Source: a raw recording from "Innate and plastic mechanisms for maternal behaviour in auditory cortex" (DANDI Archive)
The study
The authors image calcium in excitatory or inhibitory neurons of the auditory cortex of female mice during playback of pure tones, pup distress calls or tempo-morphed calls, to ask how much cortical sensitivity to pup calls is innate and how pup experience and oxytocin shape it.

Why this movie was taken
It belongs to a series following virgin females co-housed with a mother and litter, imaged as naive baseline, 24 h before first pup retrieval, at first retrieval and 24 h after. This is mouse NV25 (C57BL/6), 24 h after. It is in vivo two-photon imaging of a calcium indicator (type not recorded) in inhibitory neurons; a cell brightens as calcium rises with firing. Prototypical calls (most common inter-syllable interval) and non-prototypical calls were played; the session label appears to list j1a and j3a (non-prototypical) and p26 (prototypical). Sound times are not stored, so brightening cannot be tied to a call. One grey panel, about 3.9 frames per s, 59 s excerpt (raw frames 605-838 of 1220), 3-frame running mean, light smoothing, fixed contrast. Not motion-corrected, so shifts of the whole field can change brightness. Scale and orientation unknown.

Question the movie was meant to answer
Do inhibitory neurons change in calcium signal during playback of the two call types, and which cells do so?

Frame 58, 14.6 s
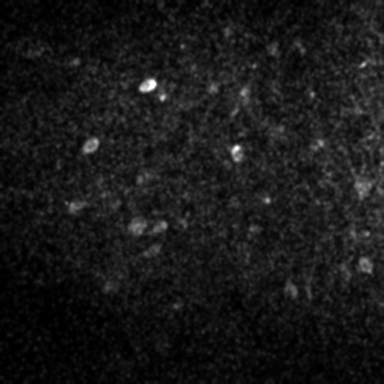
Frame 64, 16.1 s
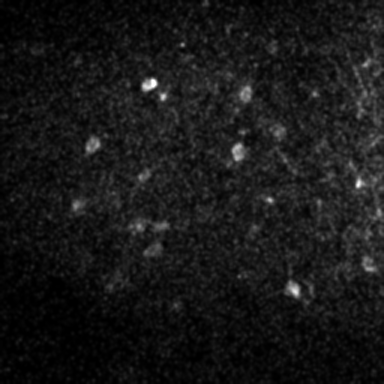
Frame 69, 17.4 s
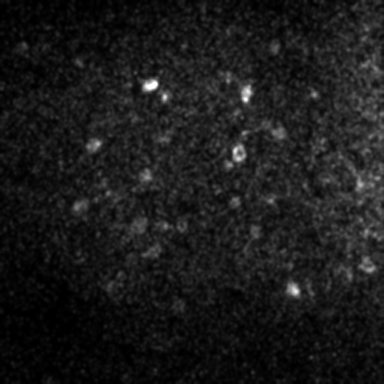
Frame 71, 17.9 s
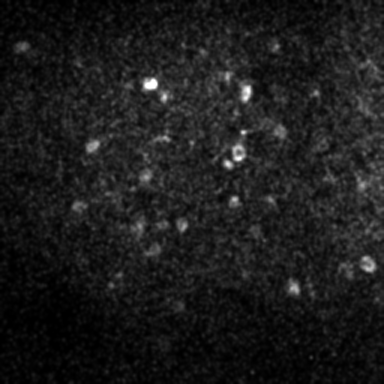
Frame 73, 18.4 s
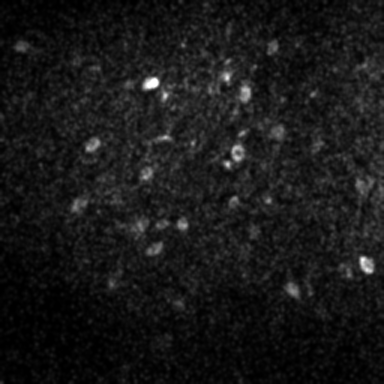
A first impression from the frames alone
A tissue slip is followed by staggered brightening of interneurons across the whole field. Seen: as the plane slips and recovers (about 13.5-17 s), the lower-right neuron rises first (peak near 16.9 s). The right-edge ring follows (18.4 s), then the soma beside the uniformly bright cell (20.2 s), the right-end cell (about 21 s) and the upper-left corner neuron (about 22 s). Most fade by 26 s. The early peaks lie to the right and the last at the far left corner, but the order between them is not strictly spatial. Established: movement and arousal recruit some cortical interneurons. Inference: a movement or arousal bout, or a sound that also startled the mouse, may have engaged cells with different latencies. A slow tilt relaxing across the field could give a similar order.

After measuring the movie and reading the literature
Inhibitory cells brighten after brain jolts
After the brain shifted under the microscope, perhaps because the mouse moved, 12 of 23 measured cells in auditory cortex brightened one after another, and 8 of those 12, in a different order, brightened again at a second jolt recorded the same day.

What cannot be tested comes first: there are no running, pupil or sound times and no static marker. So the staggered brightening is seen, and its cause is inferred.

At about 13.8 s the auditory cortex moved under the objective, sideways by at most 2.2 px and also in depth or tilt. Steady cells dimmed to about half and recovered. Over the following seconds 12 of 23 measured somata rose more than five robust deviations, one after another, up to ninefold. Neighbours diverged: the soma beside the ring rose fourfold while the ring did not.

A returning focal plane could imitate this, and for part of it I cannot exclude it. The three earliest peaks, lower-right, right-edge ring and above upper, occur while the tissue texture is still slightly abnormal. The later ones, from 20 s to the upper-left corner at 22 s, occur with texture normal.

A second recording from the same mouse and day shows the same field, with a larger displacement at 43.5-52 s. There 9 of 23 somata passed the same limit, and 8 of them were among the first 12 (chance p 0.007). In frames with normal plane similarity in both movies the counts are unchanged and amplitudes correlate at 0.65. The slip-to-slip match of 0.63 exceeds any quiet window of the second movie (maximum 0.40).

Several results cut the other way. Quiet windows late in the first movie also resemble the second slip (up to 0.48), so these cells are not exclusive to slips. At a stricter limit only 5 of 23 repeat. Five of the eight shared cells peak in the second movie at frames just below the similarity limit. A different mouse, rec_15980831, moved repeatedly with little recruitment, and another mouse's two slips are confounded by depth. The claim is therefore held to one field, one mouse and two events.

The order did not demonstrably repeat (rho 0.31, p 0.33, 12 cells), and the lower-right cell and ring swap places, although both are among the confounded cells. A right-to-left bias shares its sign across events but is significant in only one.

I favour a movement or arousal bout (0.6) over a call that also startled the mouse (0.2) or depth alone (0.15). Running-linked, heterogeneous recruitment of auditory somatostatin neurons is published (PMC10216262), fidgets elsewhere recruit stable response types (PMC9512619), and depth motion is a known confound (PMC7318612). The source paper could not be opened. What is left as new is small: a recurring subset with no proven order, in one field. Its practical use is a warning that in unaligned recordings slip periods should be flagged before cells are scored as call-responsive.

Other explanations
1. Depth or tilt makes all of it: 0.15. For: three earliest main peaks and several second-movie peaks fall at reduced similarity; the second slip displaces the field the same way in x; single-plane data cannot measure depth; fibres appear at the right. Against: the plane-matched repeat; steady cells in the second movie stay near 1.0-1.3 of baseline at 51.7-53.3 s while others rise four- to sevenfold; the lower-right cell is 220-340 during displacement, 610 at 52.2 s and about 150 by 57 s with the field still shifted by 2.3 px or more.
2. A pup call drove cells and a startle: 0.2. Calls were played in both recordings; untestable without sound times. Onsets spread over 6 s or more need more than one call or slow responses.
3. Chance coincidence: 0.05. Against: overlap p 0.007 and quiet-window control.
4. Fixed sequence or right-to-left wave: under 0.05. 12-cell half-rise rho 0.31, p 0.33; lower-right leads the ring in one (16.6 v 18.2 s) and trails it in the other (52.5 v 49.2 s). With 12 cells a weak shared order is not excluded. Counter-evidence: onset against x has the same sign in both events (rho -0.43, p 0.16; -0.71, p 0.01), perhaps from right-sided tissue change.

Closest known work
Nearest opened: PMC10216262 (passages): two-photon imaging of somatostatin and other neurons in auditory cortex aligned to running onset; mean activity rises, single cells are heterogeneous. Same: movement-linked recruitment of inhibitory auditory cells. Differs: running and pupil measured; ours has neither. Left as new: only the comparison of subset and order between two slips.
PMC9512619 (opened, passages): fidgets in visual cortex give four response types, stable across trials per neuron; anticipates a recurring subset.
PMC9279161 (opened, passages): inhibitory subtypes in visual cortex differ in state modulation.
PMC8058405 (opened, passages): running raises spontaneous firing in auditory cortex, more in narrow-spiking cells; electrodes.
PMC6751373 (opened, passages): movement and VIP activation in auditory cortex; cites raised firing of putative inhibitory units.
PMC10499203 (opened, passages): auditory cortex cells encode running speed.
PMC7318612 (opened, passages): depth motion changes apparent correlation of VIP synaptic signals with running; basis of rival 1.
PMC5030095 (abstract only): VIP, SST and PV cells rise with locomotion in visual cortex.

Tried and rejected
PROCESSING: a 3-frame running mean blurs timing by about 0.4 s either side and cannot make 2-10 s transients. Fixed contrast clips only bright pixels (up to 6.6 per 10,000), so tall peaks are understated. Single-plane projection can create false transients; that is rival 1. The excerpt was chosen upstream and limits us to one slip per recording.
REJECTED: depth as sole cause (plane-matched test); sideways shift as cause of the upper-left peak, which coincides with a -2 px shift at 22-25 s, because a -4.5 px shift in the second movie leaves it at 60-120.
WITHDRAWN: my earlier claim that the right-edge ring and above-upper peaks follow full recovery of the plane, and that the second movie's plane is simply back at baseline at 52.2 s; a check puts both just under the limit.
NOT SEPARABLE: EV44 slips. NOT TESTABLE: sound timing, running, static marker.

